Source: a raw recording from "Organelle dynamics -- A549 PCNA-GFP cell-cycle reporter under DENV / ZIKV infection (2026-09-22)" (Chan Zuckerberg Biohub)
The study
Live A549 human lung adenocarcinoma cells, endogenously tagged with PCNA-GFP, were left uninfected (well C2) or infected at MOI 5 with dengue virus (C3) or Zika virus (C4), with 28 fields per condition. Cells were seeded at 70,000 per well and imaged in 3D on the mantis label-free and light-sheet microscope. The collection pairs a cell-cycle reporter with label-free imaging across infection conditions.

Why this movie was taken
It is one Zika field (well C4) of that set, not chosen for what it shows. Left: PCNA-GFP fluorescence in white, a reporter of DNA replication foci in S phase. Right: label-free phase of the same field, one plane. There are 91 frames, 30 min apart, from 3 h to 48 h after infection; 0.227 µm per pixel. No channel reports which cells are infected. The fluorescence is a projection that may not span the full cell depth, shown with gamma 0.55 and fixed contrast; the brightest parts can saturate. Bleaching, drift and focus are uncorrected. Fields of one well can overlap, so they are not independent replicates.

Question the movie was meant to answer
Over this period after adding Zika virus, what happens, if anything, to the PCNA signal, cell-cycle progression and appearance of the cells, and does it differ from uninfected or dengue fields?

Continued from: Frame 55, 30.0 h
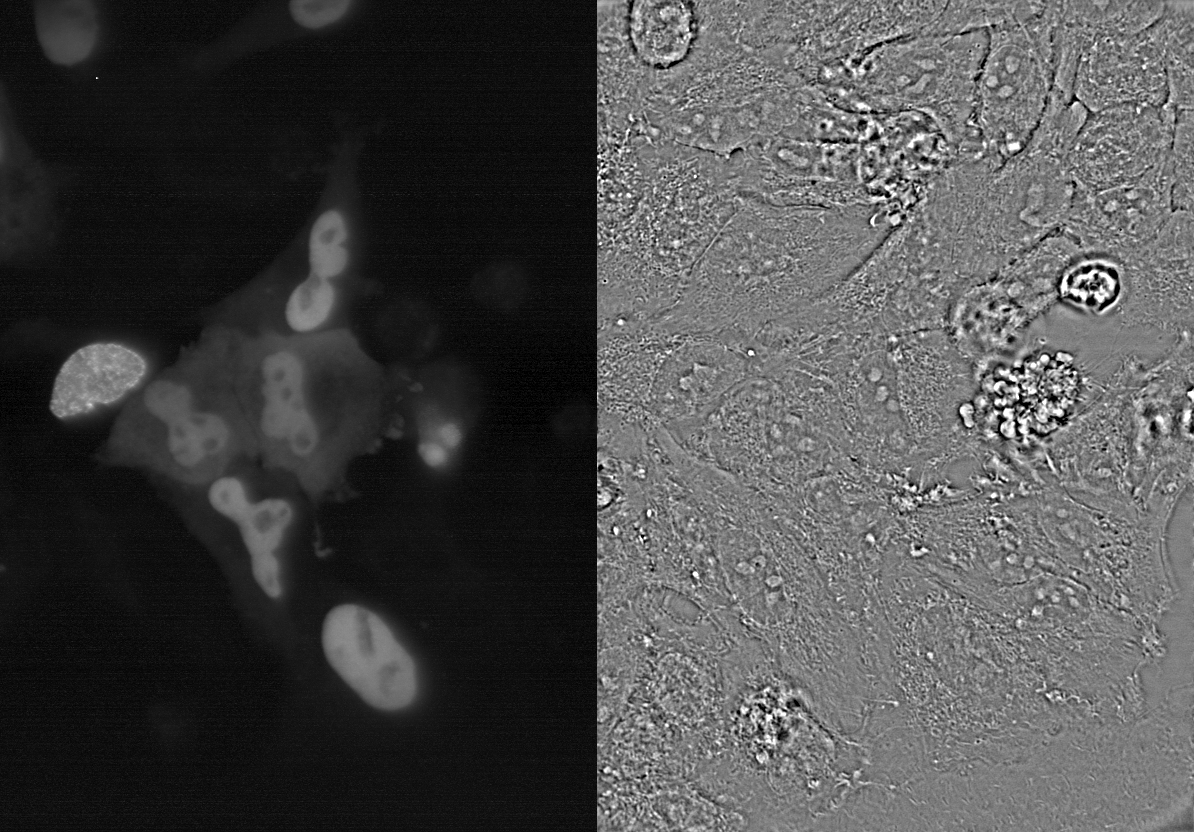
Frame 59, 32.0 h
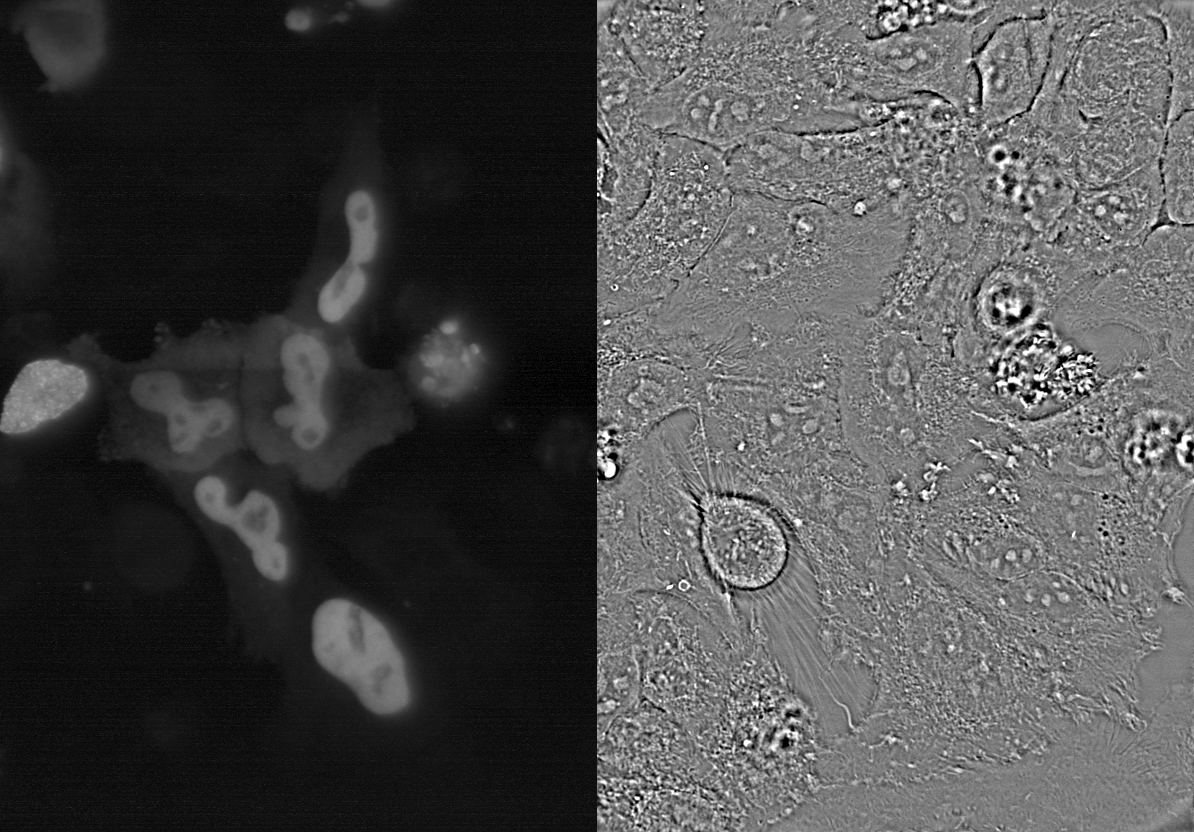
The labelled cells now divide between slow cycling and death. A second labelled cell at the upper edge, smooth since its nucleus came clearly into view near 28.5 h, appears to die: by 32.0 h small bright PCNA bodies replace its nucleus, matching a cluster of refractile blebs in phase. In the cell that died in S phase, PCNA breaks from a few compact bodies into scattered spots, fitting continued apoptotic fragmentation.

The upper-left cell that rounded at 29.5 h respreads by 30.5 h but does not rebuild a PCNA-rich nucleus: signal fills its cytoplasm around a dimmer centre still at 32.0 h. Import may have failed, or an uneven cleavage may have left both nuclei in a sister beyond the field edge; its daughters are unresolved.

Other survivors look slow. The left nucleus still holds fine foci about 14.5 h after S entry, beyond the 11 to 13 h seen earlier, and the lower cell has stayed in G2 for 4.5 h against 1 to 2 h before. The upper-central cell's daughters remain smooth, and the oval cell's daughters retain cytoplasmic PCNA 6 h after separating; all four nuclei stay lobed. Zika stress could explain this, but so could crowding or light damage.

Mitosis is not abolished: an unlabelled cell rounds on retraction fibres at 32.0 h, probably entering mitosis.

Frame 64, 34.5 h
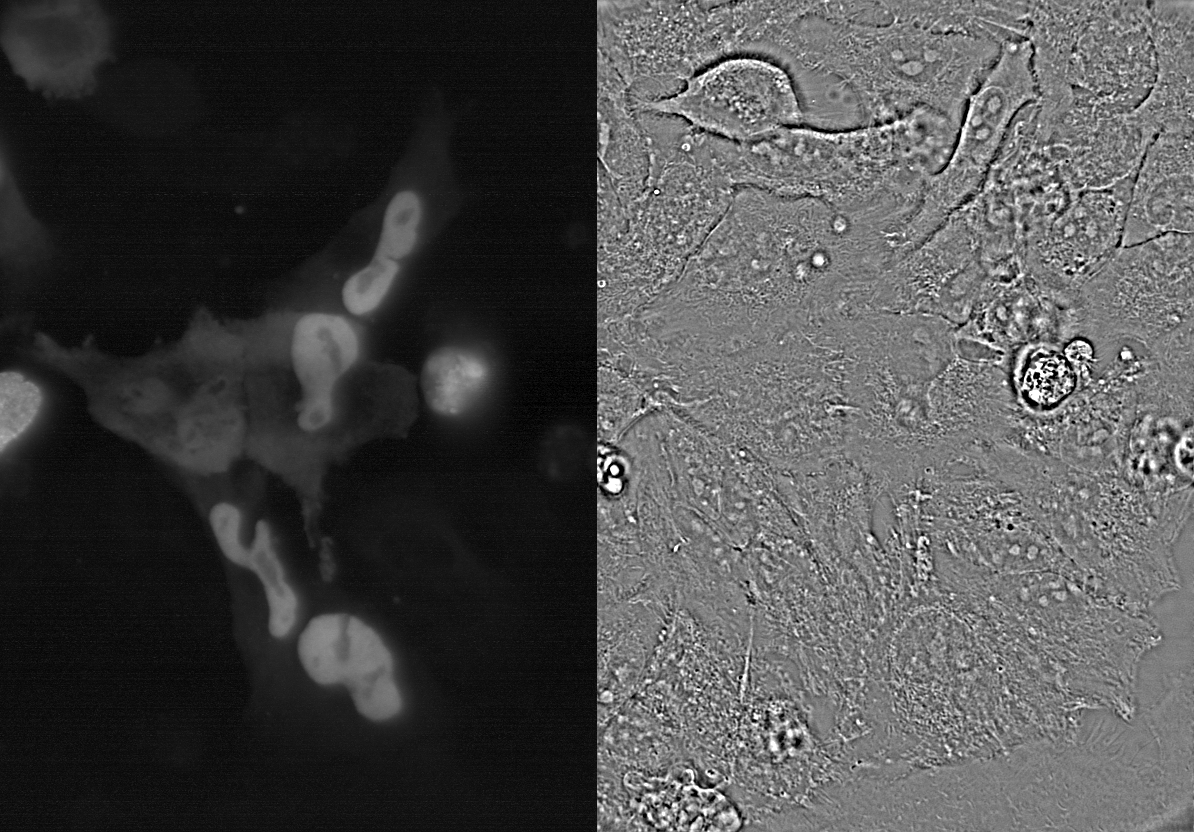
One daughter of the oval cell loses much of its nuclear PCNA. Its lobed nucleus still concentrates PCNA at 33.0 h, but by 33.5 h the nuclear excess over cytoplasm has roughly halved, and by 34.5 h its lobes are barely brighter than the cytoplasm around them. The cell stays spread, with dark nucleolus-like areas visible, so this is probably envelope rupture or transport failure rather than mitosis. It favours the leaky-envelope explanation for this daughter. Its sister keeps PCNA in the nucleus, whose upper lobe swells and rounds. Strain through narrow necks could tear an envelope; Zika damage to nuclear pores or lamina is possible but untested.

The upper-left cell's centre is still PCNA-poor about 4 h after it respread. The lower cell, about 7 h into G2, now has an indented, lobed nucleus too. The upper-central cell's daughters remain smooth 18 h after separating, and the left nucleus still holds foci after about 17 h. Both are slow, but uninfected cells of this set can also take about 20 h over S phase, so slowness alone does not point to virus. The cell dying in S phase compacts further.

The unlabelled cell rounded at 32.0 h becomes two by 32.5 h and respreads, so division continues. Another contracts at the top at 34.5 h, perhaps entering mitosis.

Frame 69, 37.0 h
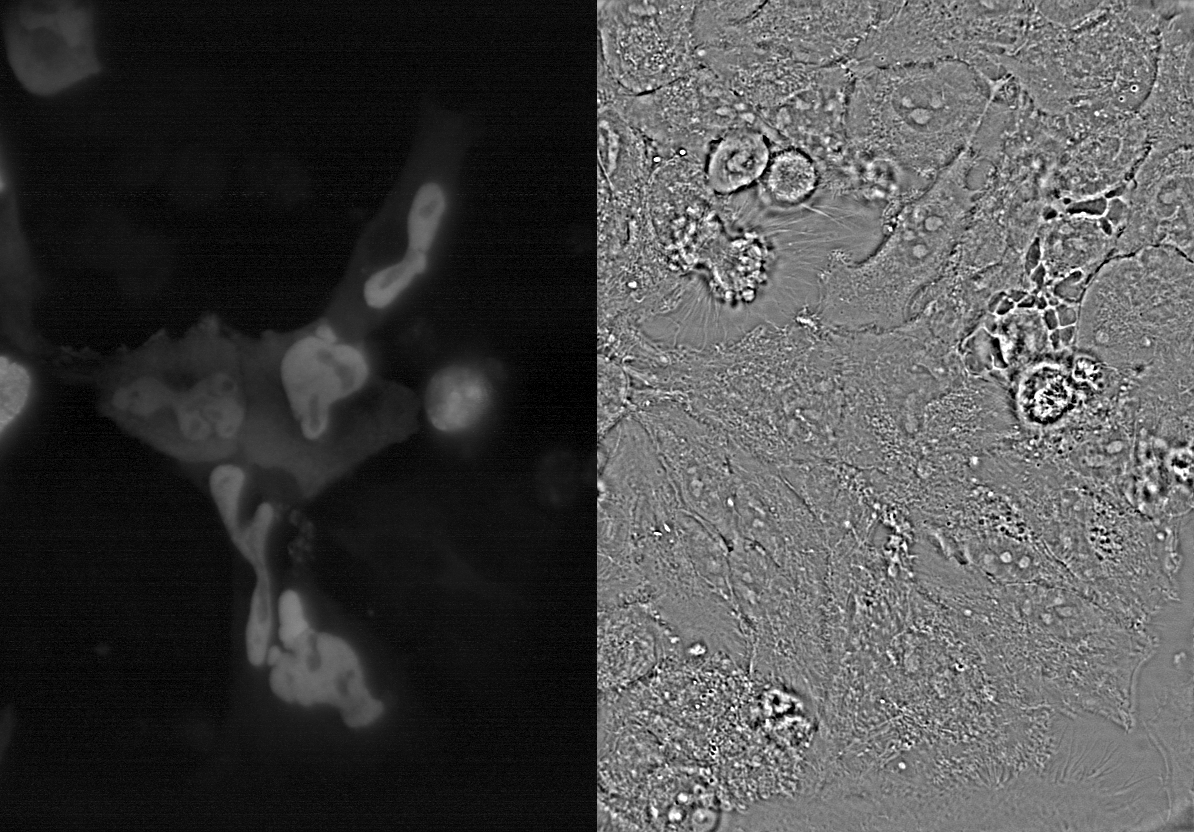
The surviving labelled cells' nuclear envelopes are deforming further. In the lower cell, about 9.5 h into G2, a small bleb appears at 35.5 h and grows by 37.0 h into an elongated lobe brighter than the main nucleus, while the nuclear body crumples. PCNA-rich nucleoplasm is probably herniating through a weakened lamina. The oval cell's PCNA-retaining daughter also broadens, indents and gains a bleb. Its leaky sister's lobes stand out slightly better from the cytoplasm, perhaps partial re-import. The upper-central cell's daughters stay smooth over 20 h after separating, with their internuclear-lobe necks drawn thinner.

Among upper-right unlabelled cells, clear polygonal compartments enlarge from 35.5 h. They could be vacuoles, known from other work on Zika (PMC7508361), or gaps opening between retracting cells.

The top cell that contracted rounds at 35.0 h and flattens by 35.5 h. Nearby, another rounds at 36.5 h and is two at 37.0 h, probably dividing, while a neighbour becomes a blebby, two-lobed body on retraction fibres, which fits cytokinesis better than a scattered apoptotic cluster, although early death remains possible. Cell division therefore continues beside these failing nuclei.

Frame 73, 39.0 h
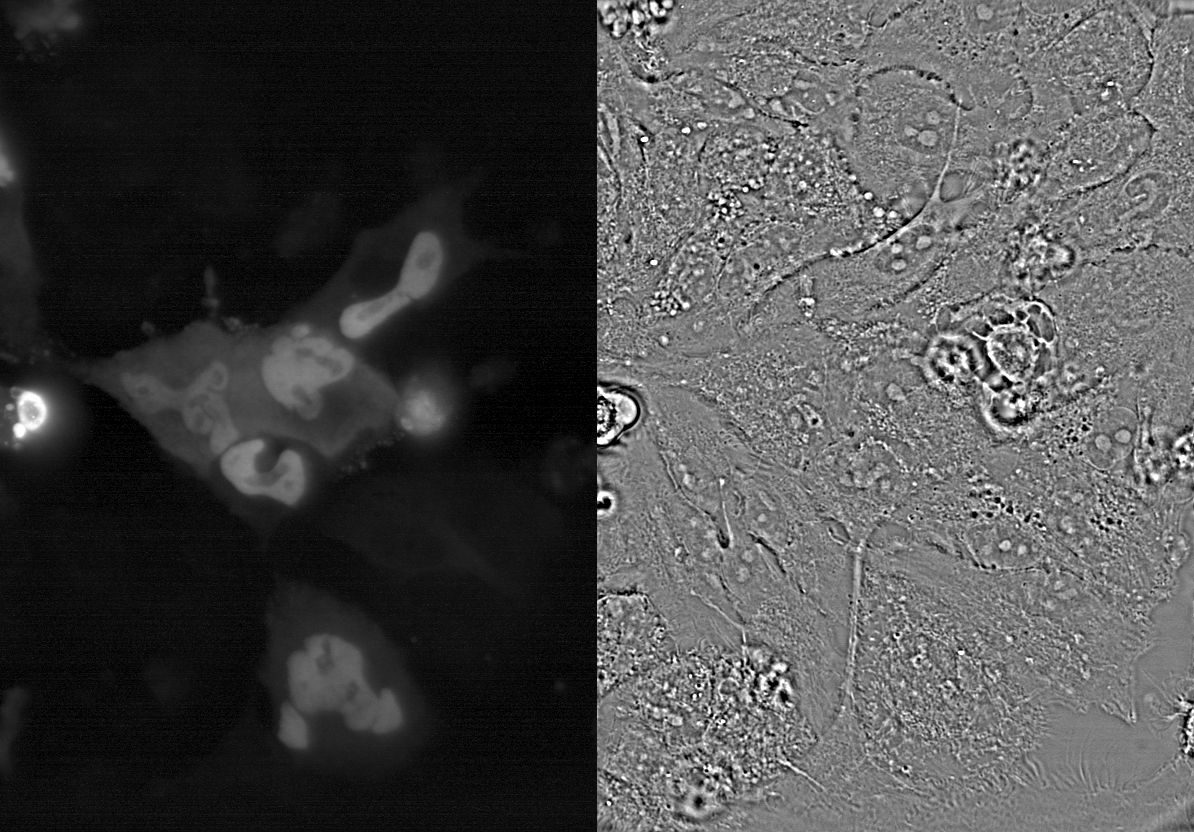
The left nucleus dies in S phase after about 20 h of replication. Still textured with foci at 37.0 h, its PCNA shrinks by 37.5 h and collapses by 38.0 h into intensely bright bodies beside refractile blebs, probably apoptotic condensation. The upper-left cell follows between 38.5 and 39.0 h, breaking into dim patches over a bleb cluster; until then its PCNA lay throughout the cell around a dimmer centre, so it never regained a PCNA-rich nucleus in the 9 h after mitosis.

The lower daughter of the upper-central cell releases its stretched nucleus: the long tail recoils by 38.0 h and the nucleus folds into a compact horseshoe by 38.5 h, still retaining PCNA. This favours mechanical tension as a cause of its deformation. The lower cell's nucleus reshapes its lobes while remaining smooth, about 11.5 h into G2.

Both upper unlabelled cells that were dividing at 37.0 h respread by 38.0 h. Of the polygonal compartments, some collapse into blebs while others ring a nucleus-like body, favouring vacuolated dying cells over simple gaps; Zika is plausible but unproven.

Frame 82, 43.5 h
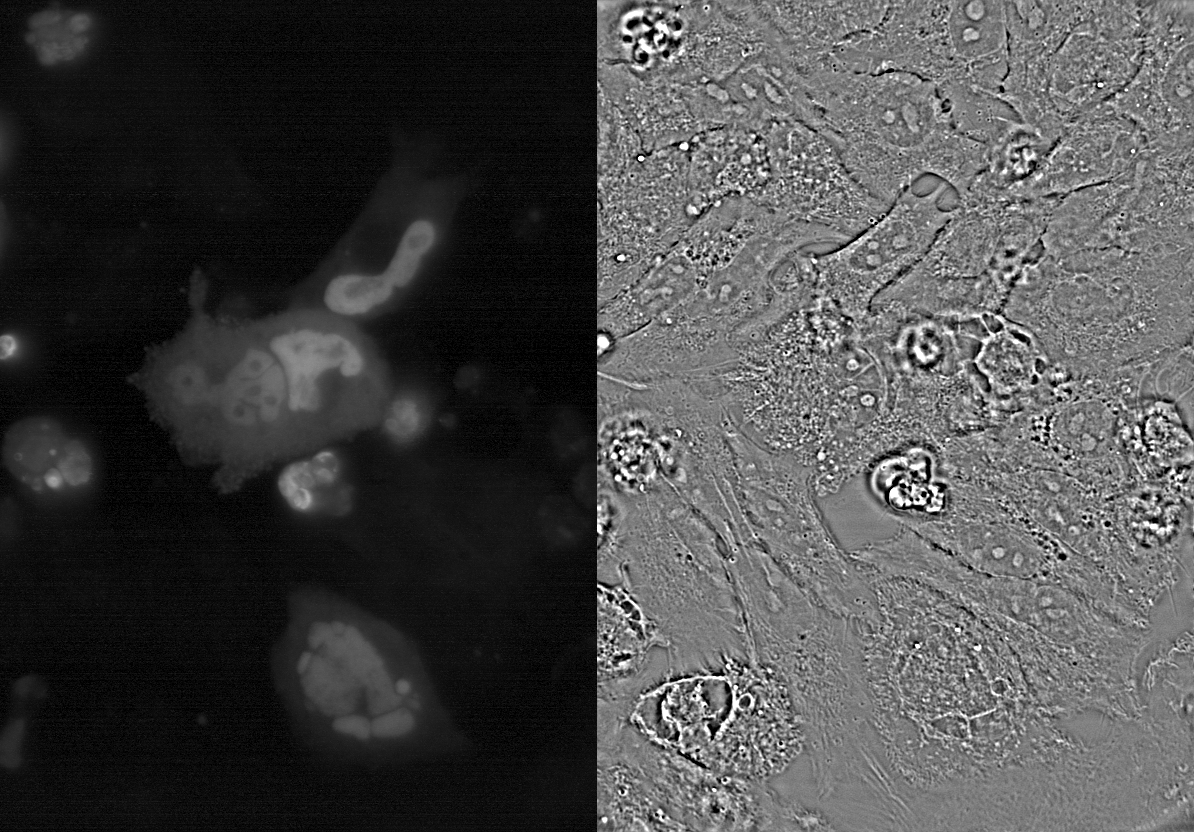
The lower daughter of the upper-central cell dies about 24 h after separating, without ever showing replication foci. Its horseshoe nucleus is intact at 40.0 h; by 40.5 h it sheds a small body and the cell's long tail beads. By 41.0 h PCNA lies in several compact pieces within refractile blebs, as expected in apoptosis, and the tail has collapsed.

Four labelled nuclei survive, none with clear foci or mitotic dispersal. The lower nucleus, about 16 h into apparent G2, divides into a main body with separate-looking lobes and micronucleus-like fragments that keep PCNA, and thin-walled clear compartments lie beside them by 42.5 h. The oval cell's leaky daughter shows clearer lobes up to 41.5 h, but their excess over cytoplasm has fallen back by 42.5 h, when its tail has also retracted, so any re-import was partial. Its nucleus presses against its sister's in apparently continuous cytoplasm, perhaps overlapping cells or fusion.

In an unlabelled lower-left cell, clear compartments open around the nucleus from 39.5 h while the cell stays spread. This strengthens the case for perinuclear vacuolation, like the ER-derived vacuoles reported for Zika, though infection remains unmarked here.

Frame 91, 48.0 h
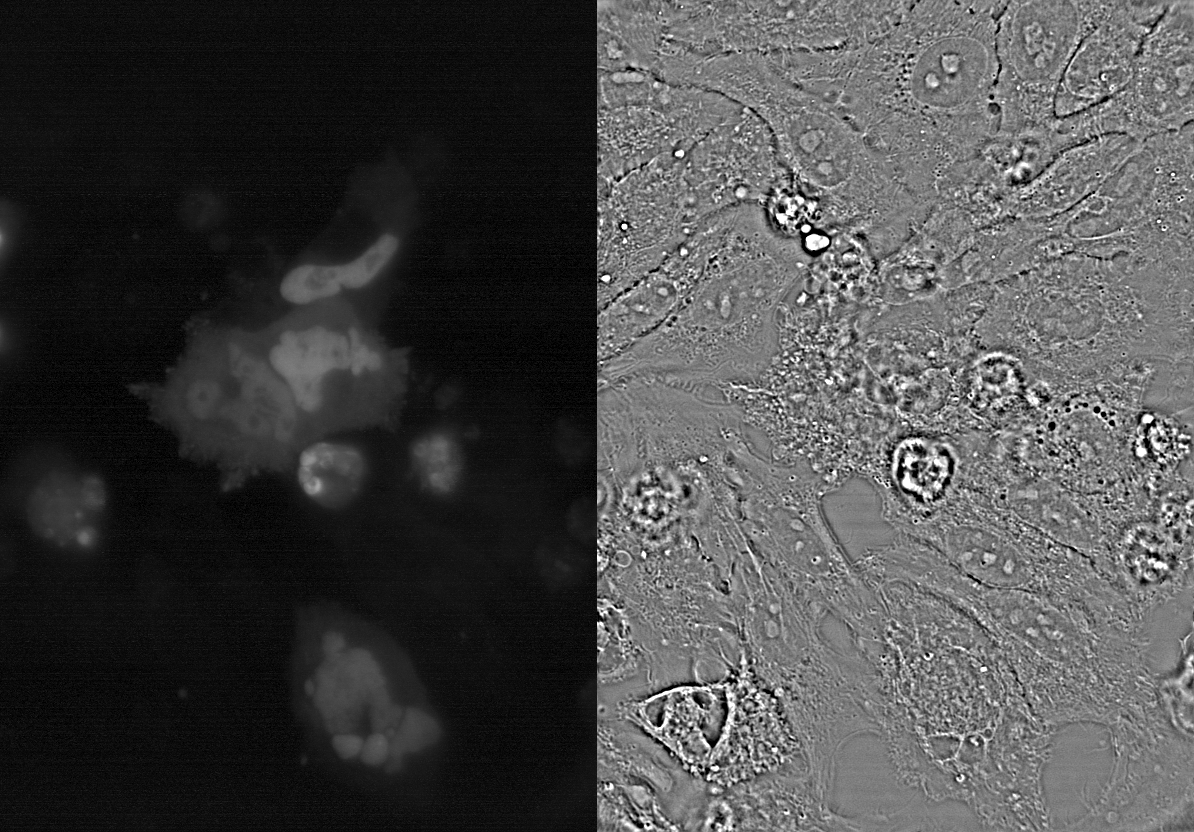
The four surviving labelled cells end the movie stalled: none shows replication foci or mitosis. The remaining upper-central daughter has stayed smooth for about 31 h since separating, the oval cell's daughters for 22 h, and the lower cell for about 20 h after S. "G2" is now uncertain for the lower cell, since arrest or slipping out of the cycle would look the same. Its nuclear lobes keep rearranging, with thin-walled clear compartments beside them. The leaky daughter holds steady with lobes only about 1.6 to 1.8 times its cytoplasm, so it never regains retention; its sister keeps PCNA but grows a ragged lobe.

A vacuolated unlabelled cell collapses into a blebbed body by 46.0 h, linking vacuolation to death, while the lower-left one stays spread. Another rounds at 46.5 h, is joined by a second refractile body at 47.5 h, and both are compact by 48.0 h, probably apoptotic, although blebby cytokinesis is possible.

Many unlabelled cells remain intact. Nuclear fragmentation, vacuolation and death fit Zika damage. Slow cycling and cytoplasmic PCNA are weaker evidence, because uninfected fields of this set also contain long smooth-PCNA cells and late-born daughters with cytoplasmic PCNA. Attribution still needs an infection marker.

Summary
PCNA, the DNA sliding clamp, gathers into foci at replication sites in S phase, is smooth in the nucleus in G1 and G2, and spreads through the cell when the envelope breaks down in mitosis. Until about 27 h these A549 cells cycled asynchronously. Nuclei entered S at 4, 11, 14.5 and 16 to 17.5 h, moved from fine foci to large late clusters, and completed S in about 11 to 13 h. G2 usually lasted 1 to 2 h, and mitosis was quick. One daughter born near 11 h already had a long G1.

From about 27 to 28.5 h the labelled cells changed. Nuclei became lobed, and no labelled cell clearly entered S after 17.5 h. Cells born from 26 h on regained nuclear PCNA slowly or not at all: one daughter lost retention at 33.5 h, and a cell in mitosis at 29.5 h never regained a PCNA-rich nucleus. Labelled cells died at 30, 32, 38, 39 and 41 h, probably by apoptosis. Unlabelled deaths began by 17 h, yet unlabelled divisions were still seen around 37 h. Perinuclear compartments, probably vacuoles, opened in some unlabelled cells from 35.5 to 40 h. At 48 h the four surviving labelled cells showed neither foci nor mitosis.

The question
This movie answers it partly. After Zika was added, cells at first replicated and divided without a visible block (fine foci at 10.5 h, late-S clusters at 22.5 h). Later, labelled cells had long smooth-PCNA periods, prolonged S phase, deformed nuclei and death (32 and 48 h). PCNA looked dimmer by 48 h, but bleaching and focus are uncorrected, so lower expression cannot be inferred.

Two uninfected fields sharpen this. Their sheets stayed intact and filled in, labelled cells still entered S at about 41 h and divided at about 46 h, and no labelled death was seen in the times compared. Yet they also contained nuclei smooth for over 20 h, sisters that spent about 20 h in S, and late-born daughters with cytoplasmic PCNA to 48 h. Those slow-cycling and import signs are therefore not specific to Zika. Death, vacuolation and extreme nuclear fragmentation separate this field better from uninfected ones. A second Zika field also showed many deaths and a vacuolated cell. One dengue field likewise ended with lobed nuclei, many blebbed cells and no replicating labelled nuclei, so nothing here clearly distinguishes the viruses. Infection is unmarked and few cells are labelled.

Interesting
1. Nuclei lobe and can leak. Both daughters of two mothers lobed, but so did the lower cell, which never divided during the movie, so faulty post-mitotic reshaping cannot explain every case. Milder lobing and cytoplasmic PCNA occur without virus. Nuclear recoil at 38 h suggests tension; vacuoles pressing on the nucleus, viral cytoskeletal remodelling or lamina damage are possible. Confidence is high for lobing, moderate for leakage. Test with lamin, tubulin and Zika envelope staining, an NLS reporter, and contractility inhibitors.

2. Two nuclei died while still replicating, after about 14 and 20 h in S. Replication stress could have triggered death, or an unrelated death programme could have struck slow cells. Uninfected sisters finished a 20 h S phase alive, so a long S is not lethal by itself. Confidence is high for timing, low for cause. Test with EdU pulses, γH2AX and live caspase reporters, with and without caspase inhibition.

3. Labelled cells fared worse than many unlabelled neighbours, which kept smooth nuclei at 48 h. Unequal infection, clonal differences, or GFP-linked phototoxicity could explain this. Labelled cells in the uninfected fields survived the same imaging, which argues against light damage alone. Confidence is low, given the small sample. Test by counting fates in all fields of each well, varying light dose, and staining viral RNA at the endpoint.

